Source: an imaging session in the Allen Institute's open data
# Motor cortex on its first day with a brain-computer interface: a neuron that pauses for a drink, and a few that fall quiet when the water stops

On her first day with a brain-computer interface, a mouse had one neuron in her motor cortex coupled to a motorised water spout. The brighter the neuron glowed, the faster the water came. She earned 70 rewards in under 14 minutes, which looks like mastery. The cells suggest something less finished. The chosen neuron was almost silent through the first seven rewards. Once active, it was often as busy between trials as within them, and its most dependable act was to pause as each drink began.

The session also contains an accidental experiment. The image dimmed, the spout stopped arriving, and twice the mouse went a minute without water. Each time, a small set of intensely active neurons carried on for a while and then shut down, while most of the population changed little. The clearest signals here followed licking, drinking and the mouse's apparent engagement.

## The circuit and the task

Layer 2/3 of motor cortex is a recurrent network of excitatory pyramidal cells and inhibitory interneurons. It combines input from sensory cortex, frontal cortex and thalamus, and passes the result to the deeper neurons that command movement. In ordinary learning nobody knows which of its cells deserve credit for a success. An interface settles the question by making one cell, the conditioned neuron, responsible for the outcome. In published work on this task, mice raised that cell's activity within tens of trials while most of its neighbours changed little (Daie et al., 2026, bioRxiv preprint).

This mouse was a five-month-old female whose excitatory neurons made the calcium indicator jGCaMP8s. A two-photon microscope imaged one plane of primary motor cortex, 150 µm deep, 58 times a second. Of 287 cells, 239 produced at least five clear calcium transients, and these are the population described here. Activity is given as the percentage by which a cell's fluorescence exceeded its quiet baseline, after allowing for the dimming; noise alone gives a typical cell about 7%. A burst of the conditioned neuron means a peak more than 50% above baseline.

Each trial began with a tone and the spout out of reach. Whenever the conditioned neuron's brightness exceeded a threshold, the spout advanced, with a delay of about 0.3 s. If it arrived within 10 s, a lick released water. The spout then stayed at the mouth, and the next trial could not begin until the neuron had dropped below threshold. The gain, or spout speed for a given brightness, was reset four times. The mouse succeeded on 70 of 81 completed trials, a median of 2.7 s after the tone. The same cells were imaged at rest for 51 s before the task and 36 s after it.

All measurements below come from this one session. Licks were registered only when the tongue touched the spout, and no record of pupil, whisker or limb movement was available.

## The neuron was rewarded before it did anything

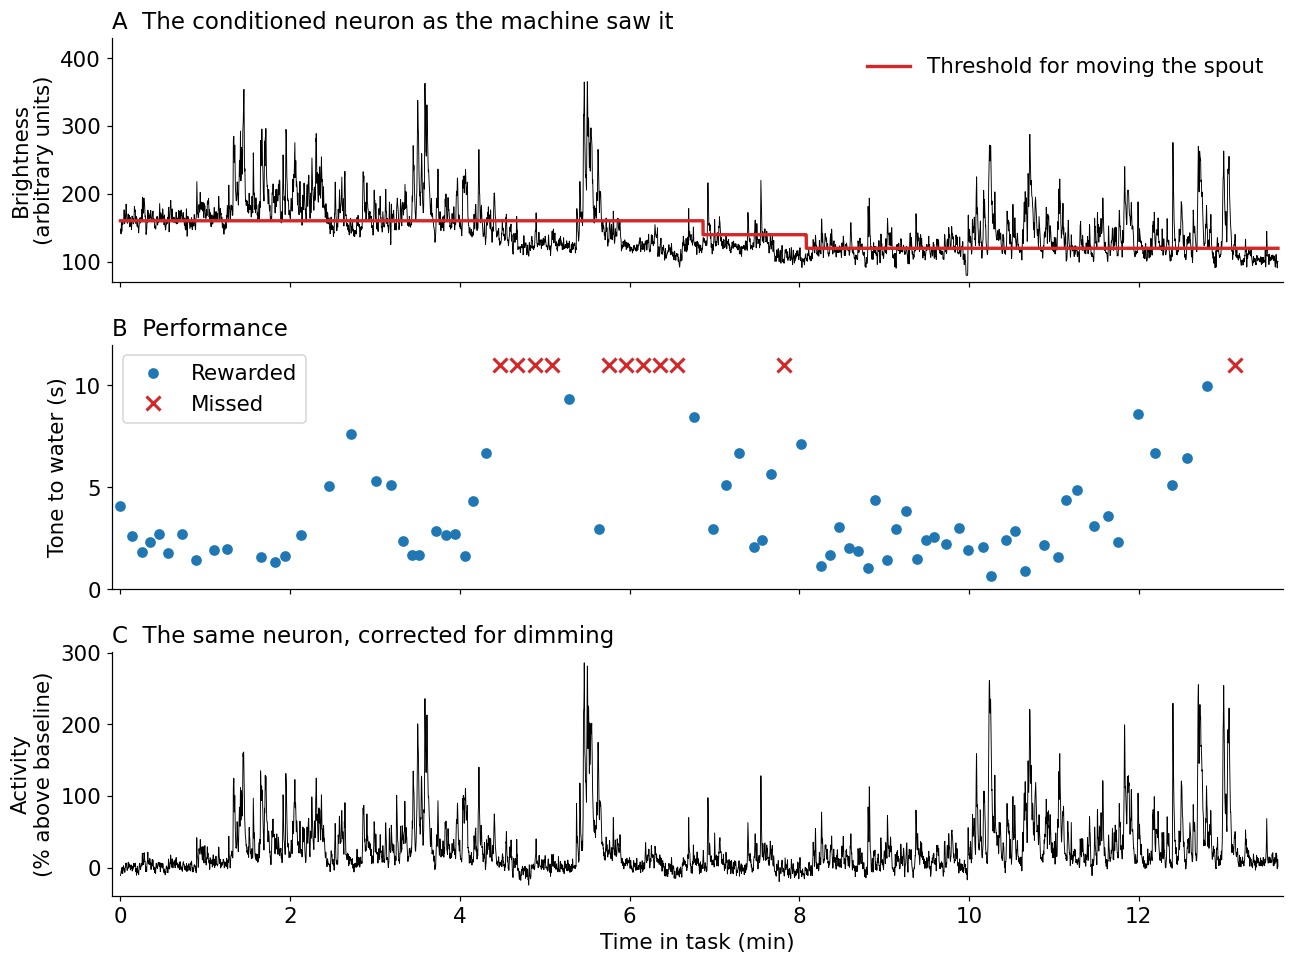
The threshold began at the neuron's resting brightness (panel A), so random flicker in the measurement was enough to nudge the spout. In the first seven trials the cell averaged just 4% above baseline and produced no burst. The spout still arrived in a median of 2.4 s, close to the 2.6 s expected from flicker alone. Over the whole session, 33 of the 70 rewards came without a burst during the approach.

Meanwhile the field lost a third of its brightness. Cell bodies and the neuropil, the mesh of axons and dendrites around them, faded by the same proportion, which points to an optical cause. The neuron's resting level sank beneath the threshold, the gain had been cut to about a third, and nine of the eleven trials from 28 to 38 failed. This left two droughts, of 61 and 72 s. Success returned after the gain was raised and the threshold lowered in two steps. On every missed trial the resting level lay 13–28% below threshold, against a median of 3% below on rewarded trials.

The cell did contribute. In trials 48–62 the spout arrived in 2.1 s, where flicker would have needed about 5 s. But the success rate says little about learning here, and the circuit received an ambiguous lesson, since water followed both bursts and near silence.

## Its activity rose and fell over minutes

The conditioned neuron produced its first burst 80 s into the task (panel C above). Its activity during trials climbed from 4% to 43% in trials 8–27. Over those opening 27 trials, its activity just before reward grew faster than that of all but three of the 239 cells. Taken alone, this resembles the rapid, selective learning reported for the task.

The rest of the session complicates that reading. Activity during trials fell to 7% in trials 39–47, recovered to 23% in trials 48–62, and reached 52% in trials 63–80. The two most active periods roughly coincided with the lowest gains, when a reward demanded most, although the first rise came before any cut. Across all rewards there was no reliable upward trend (rank correlation 0.18), and the cell's growth ranked only 51st. It had also averaged about 20% at rest before the task, so part of the early rise was a return from unusual silence.

Nor was the extra activity confined to the time when it was useful. In the two most active periods, the cell averaged 37% and 56% between trials, much as it did within them. Activity in a trial predicted activity in the following interval (rank correlation 0.63). Only in trials 48–62 was the cell clearly more active within trials than between them, at 23% against 10%.

These swings were largely its own. The other 238 cells together predicted at most 3% of its moment-to-moment variance in held-out stretches, compared with a median of roughly 20% for the 30 cells with the cleanest signals. A plausible mechanism is a slow change in the cell's excitability, or in an input that few of its imaged neighbours share. Reward may have encouraged that state, but one session cannot separate reinforcement from spontaneous waxing and waning.

## The neuron paused for the first second of drinking

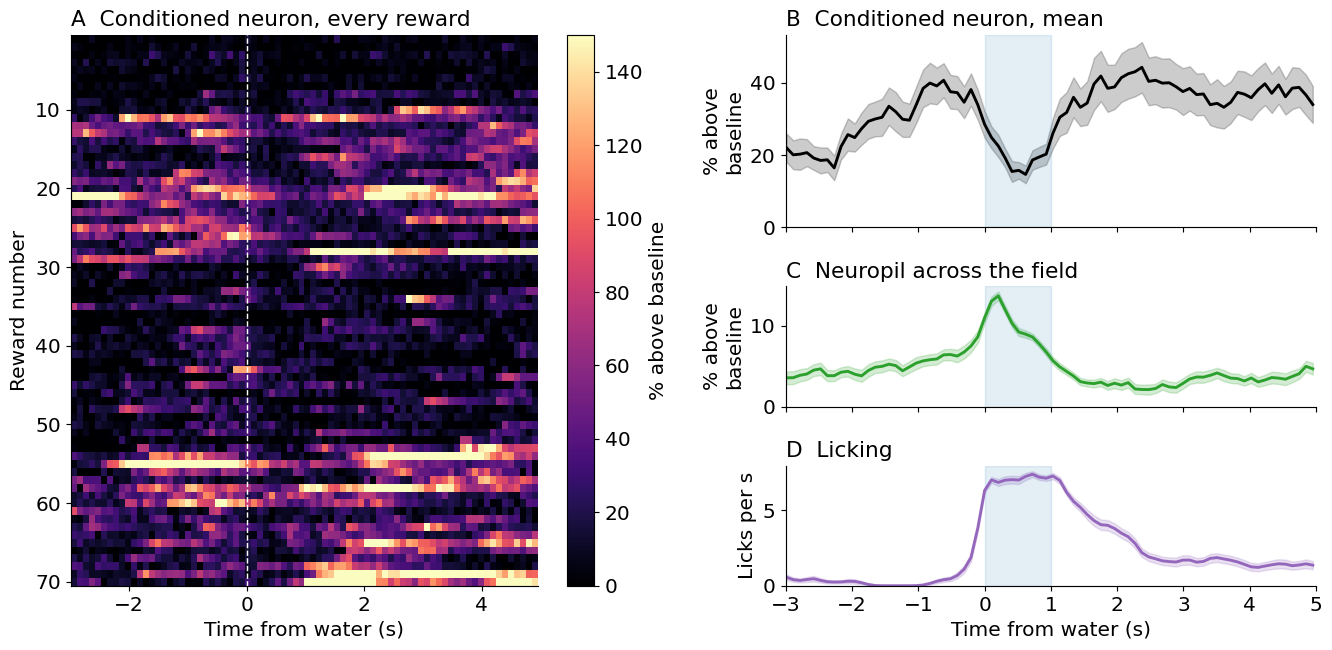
The conditioned neuron's activity averaged 38% just before water, fell to 17% between 0.3 and 0.9 s afterwards, and was back at 39% between 1.5 and 3.5 s (panels A and B; shading around the means is the standard error). It fell on 63 of 70 rewards. Of its 121 bursts, one peaked in the first second of drinking, where chance would have placed ten. Relative to its own variability, this was among the three deepest dips in the population. The fall began 0.1–0.2 s before the water, as licking started, and was nearly half complete when the drop was released.

Some fall is expected, because activity brings the spout and all activity eventually subsides. Yet when the cell reached the same level at other times, it declined only to 33% over the same delay. The pause was present in the raw fluorescence and in both of the cell's active periods. It also ran against the surrounding tissue: the neuropil reached its peak 0.2 s after water, while the tongue was licking about seven times a second (panels C and D).

Then the neuron came back, and the wait from water to the next tone ranged from 3.5 to 22 s. Eighteen of its 20 largest bursts, the greatest nearly 300% above baseline, came between the end of the pause and the next tone. That is mostly a product of the rules, since an active spell quickly earns water and then holds up the next trial. The same recording, played backwards through a simulation of the task, still put about 15 of the 20 in those intervals, but produced no pause.

Daie and colleagues also found raised activity after reward, and attributed it to activity lingering from late in the trial. In this cell the later activity consisted of new bursts, separated from the earlier ones by a gap.

Because the pause began before the water, tasting it is an unlikely trigger. One possibility is that the input that launches drinking also recruits local inhibition, which briefly holds this cell down. Alternatively, the cell may be driven by a movement that the mouse suspends in order to drink. Reward is known to activate VIP interneurons across the cortex (Szadai et al., 2022, eLife), but those mainly release pyramidal cells from inhibition, so they offer no simple explanation for a pause. Interneurons were not recorded here. If water triggers plasticity, it may have to credit this cell through a trace of its earlier activity.

## Fourteen cells fell quiet when the task stopped paying

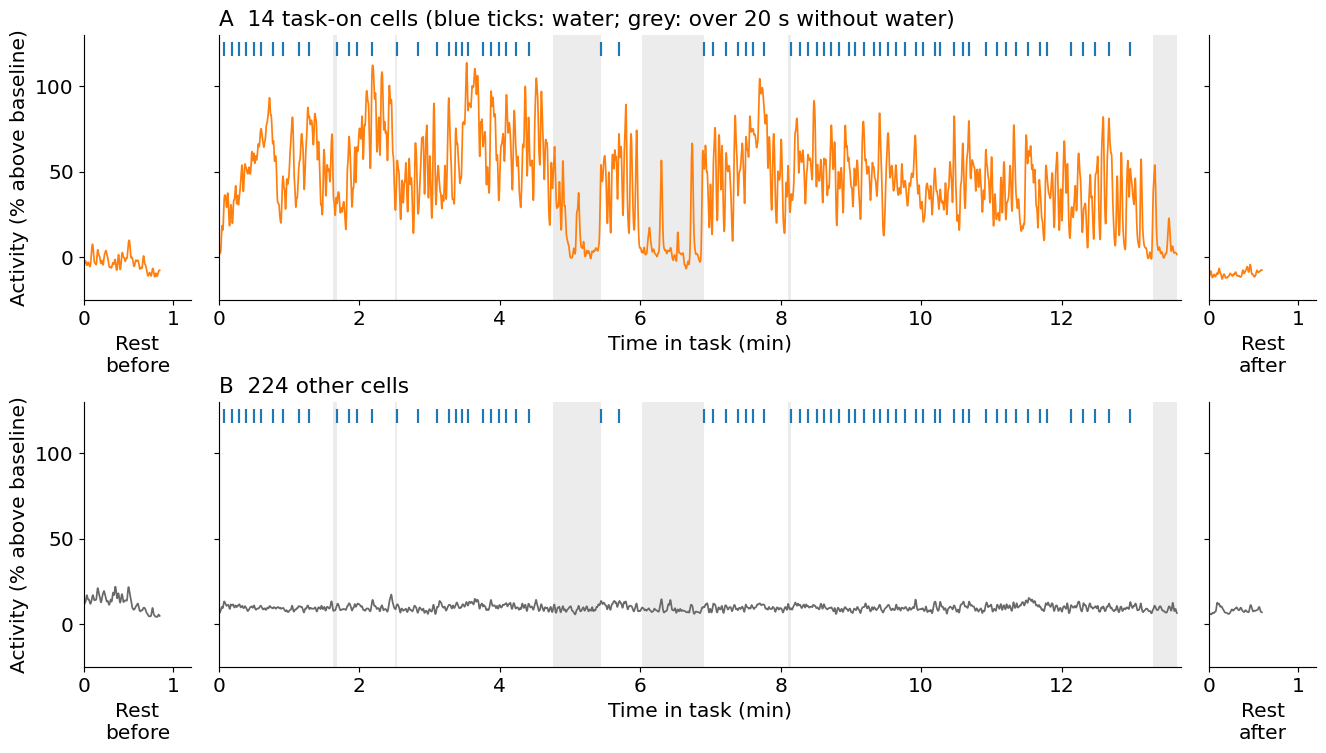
Fourteen cells, 6% of the population, rose by more than 25 percentage points between the initial rest and the first 15 trials. Together these task-on cells went from about baseline to 57% above it. Their activity fluctuated but rarely returned to baseline between rewards.

The droughts played no part in choosing these cells, yet they fell quiet in both. They averaged about 60% in the rewarded stretches on either side, and 12% once more than 20 s had passed without water. Ten of the 14 lost more than half their activity. The other 224 cells moved only from 10% to 9%, although about 20 of them fell by more than ten points. The nearby neuropil went from 7% to 3%. The task-on cells fell quiet a third time when rewards ceased at the end of the session, and stayed quiet in the final rest. The conditioned neuron also sank, from 29% to 5%, but its silence partly caused the droughts.

The group did not fade smoothly. Its activity came in surges that became rarer, from about 13 a minute to four, each halving within about a second in mid-drought. It fell quiet roughly 30, 15 and 10 s into the three unrewarded stretches. Recovery was abrupt. It began about 0.5 s before the water that ended the first drought, together with the first lick, and 1.5 s before the water that ended the second, as the spout drew near.

Water itself was therefore unnecessary to start these cells, and contact with the spout was unnecessary to sustain them. During rewarded stretches they averaged 57% even when the tongue had not touched it for two seconds. Loss of focus is an unlikely explanation, because the occasional surges in mid-drought were still large.

These cells may reflect engagement, but that need not mean a lingering expectation of water. Bouts of mouth movement or licking at empty air, growing rarer as the mouse gave up, could produce the same surges and would have gone unregistered. In other tasks, mice pass between engaged and disengaged states that can be predicted from arousal and uninstructed movements (Hulsey et al., 2024, Cell Reports). This recording cannot separate those ingredients, or exclude a sensory response to the moving spout.

## Drinking set off a sequence that survived the droughts

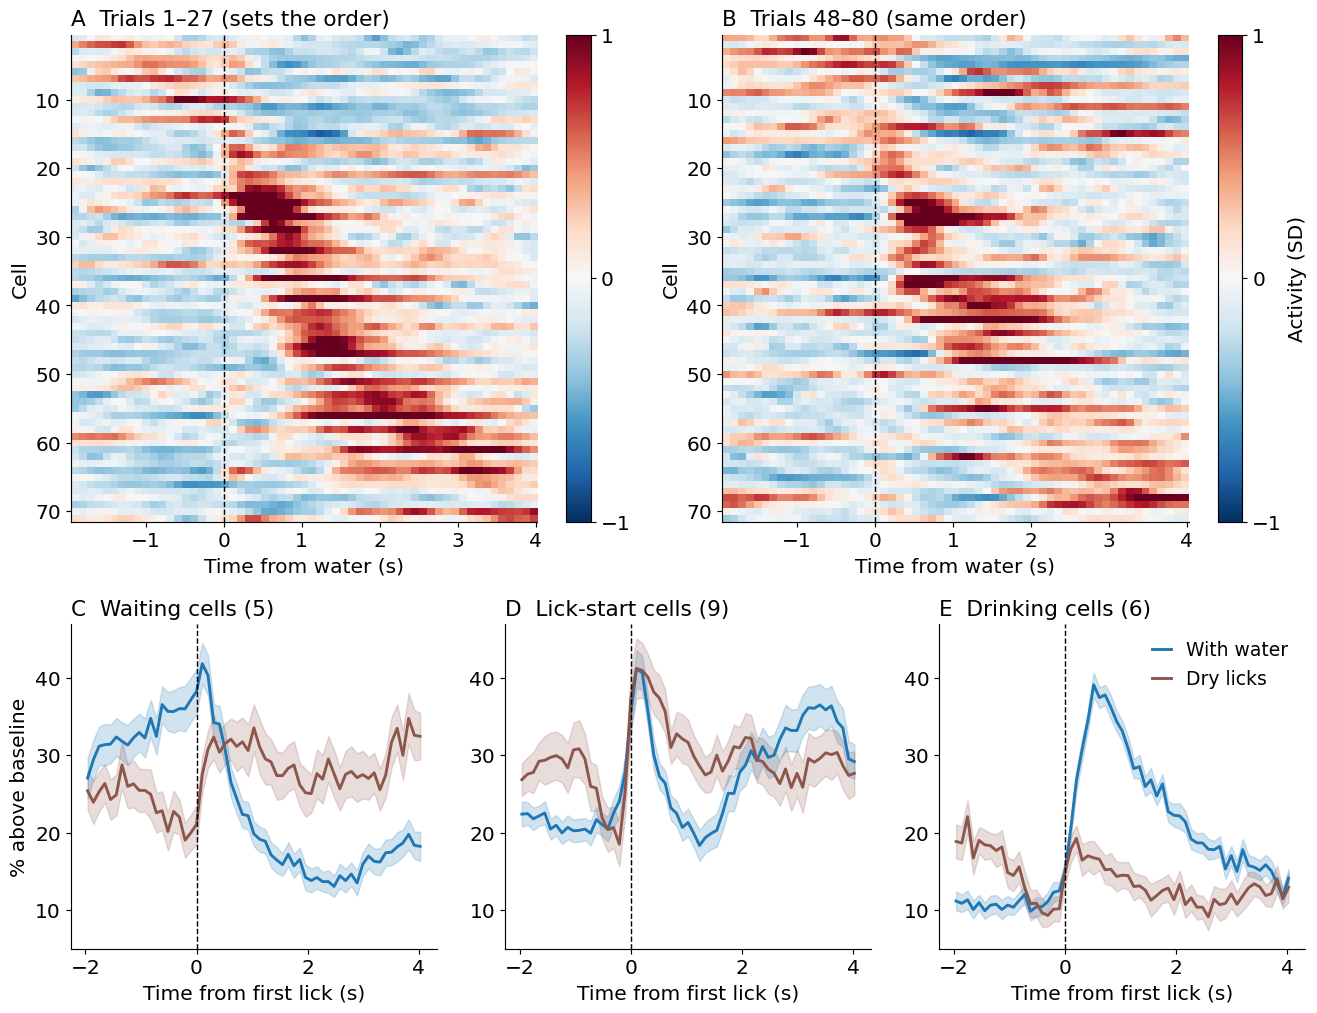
Seventy-one of the 239 cells, or 30%, produced transients reliably timed to the seconds around water. Including small fluctuations raises that to 60%, but those are easily contaminated by neuropil and brain movement. Downward deflections of the same size as the transients, a check on such artefacts, picked out fewer than ten cells. The tone mattered less than the water and its accompanying licking. In equally short windows around each event, 14 cells were timed to the tone and 43 to water.

Most of the 71 cells followed the outcome. Nine peaked in the two seconds before water, 24 in the first second after it, 28 between 1 and 2.5 s, and ten later still. Individual cells were intermittent: the typical one produced a clear transient at its preferred moment on 31% of rewards. Each drink thus strongly recruited a different subset of a roughly ordered sequence.

The order largely held from the early trials to the late ones, across the droughts and the dimming (panels A and B, with each cell scaled by its own standard deviation). Early and late time courses were positively correlated in 67 of the 71 cells, with a median correlation of 0.61. Random divisions of the same trials gave 0.71, so there was modest but measurable drift. Nine cells changed their time course significantly, where fewer than one would by chance, and only one showed a clear reversal. Shifts of focus could account for some of this.

The sequence probably reflects inputs that arrive at successive stages of a familiar act: reaching with the tongue, lapping, swallowing and stopping. That would explain why it was already present in the first few minutes of a new task.

## Small groups distinguished licking from drinking

Most pairs of cells were nearly independent, with a mean correlation of 0.02, and only about one pair in 200 exceeded 0.3. Against that background a few small groups acted together. Three, which overlap with the task-on cells, had clear relations to behaviour. Forty-two bouts of dry licking, which released no new water and mostly came within 10 s of a drink, help to tell them apart (panels C to E above).

Nine lick-start cells became active as a bout began, whether or not it brought water. They rose by 16 percentage points with water and 17 without. They subsided during steady drinking and returned about three seconds in, as licking became sporadic. They were the tightest of the three groups, with a mean pairwise correlation of 0.37, which was unchanged in the stretches of the session not used to identify them.

Six drinking cells peaked half a second after water. Around one second into the bout they had risen by 22 points, and the group rose on 69 of 70 rewards. Dry bouts raised them by only a few points. Five waiting cells did roughly the opposite. They were active as the spout approached and dropped by 14 points during drinking, whereas dry licking raised them by 9. The waiting group was the least secure: its correlation fell from 0.24 to 0.10 in held-out stretches, while that of the drinking group fell only from 0.25 to 0.20.

The conditioned neuron showed no average pause during dry bouts. Its pause therefore seems to belong to the start of a drink, and a lick alone was not enough to cause it.

The simplest reading is that some cells receive a signal for starting a movement, while others receive feedback from consuming water. The drinking cells need not encode the value of the reward. Dry bouts were less vigorous, with 4.6 licks in the first second against 7.8, and presumably involved less swallowing.

## Rest preserved little of the task's pattern

The cortex was not quiet at rest. Leaving aside the task-on cells and the conditioned neuron, cells averaged about three clear transients a minute before the task, and about 1.5 both during and after it. The first rest, which held surges shared across the field, began a minute after an 18-minute block of optical stimulation and may not be a neutral baseline.

The pattern of pairwise correlations at rest resembled that in the task only faintly, with a similarity of 0.08 before and 0.11 after, where 1 would be identical. Both exceeded chance, but their difference is too small to read as an imprint of learning. Equally short stretches of the task matched the remainder of the task at about 0.3, so the brevity of the rests is not the whole explanation. The second rest had little stable pattern of its own, its two halves matching at only 0.05. The lick-start cells were correlated at 0.18 in the first rest and 0.03 in the second, when they were almost silent.

A reasonable guess is that the groups are assembled mainly by inputs that arrive during behaviour. Cells that barely fire at rest, however, cannot reveal how they are wired.

## What this first day suggests

This patch of cortex already had a fairly stable way of representing a drink, and a few cells that stayed active as long as drinks kept coming. It showed no firm sign of a command that turned the conditioned neuron on for the trial and off afterwards. One guess is that a beginner first keeps a promising cell generally excitable and only later learns when to use it. If so, the cell's activity should become concentrated within trials on later days, while the drinking sequence stays much as it is.

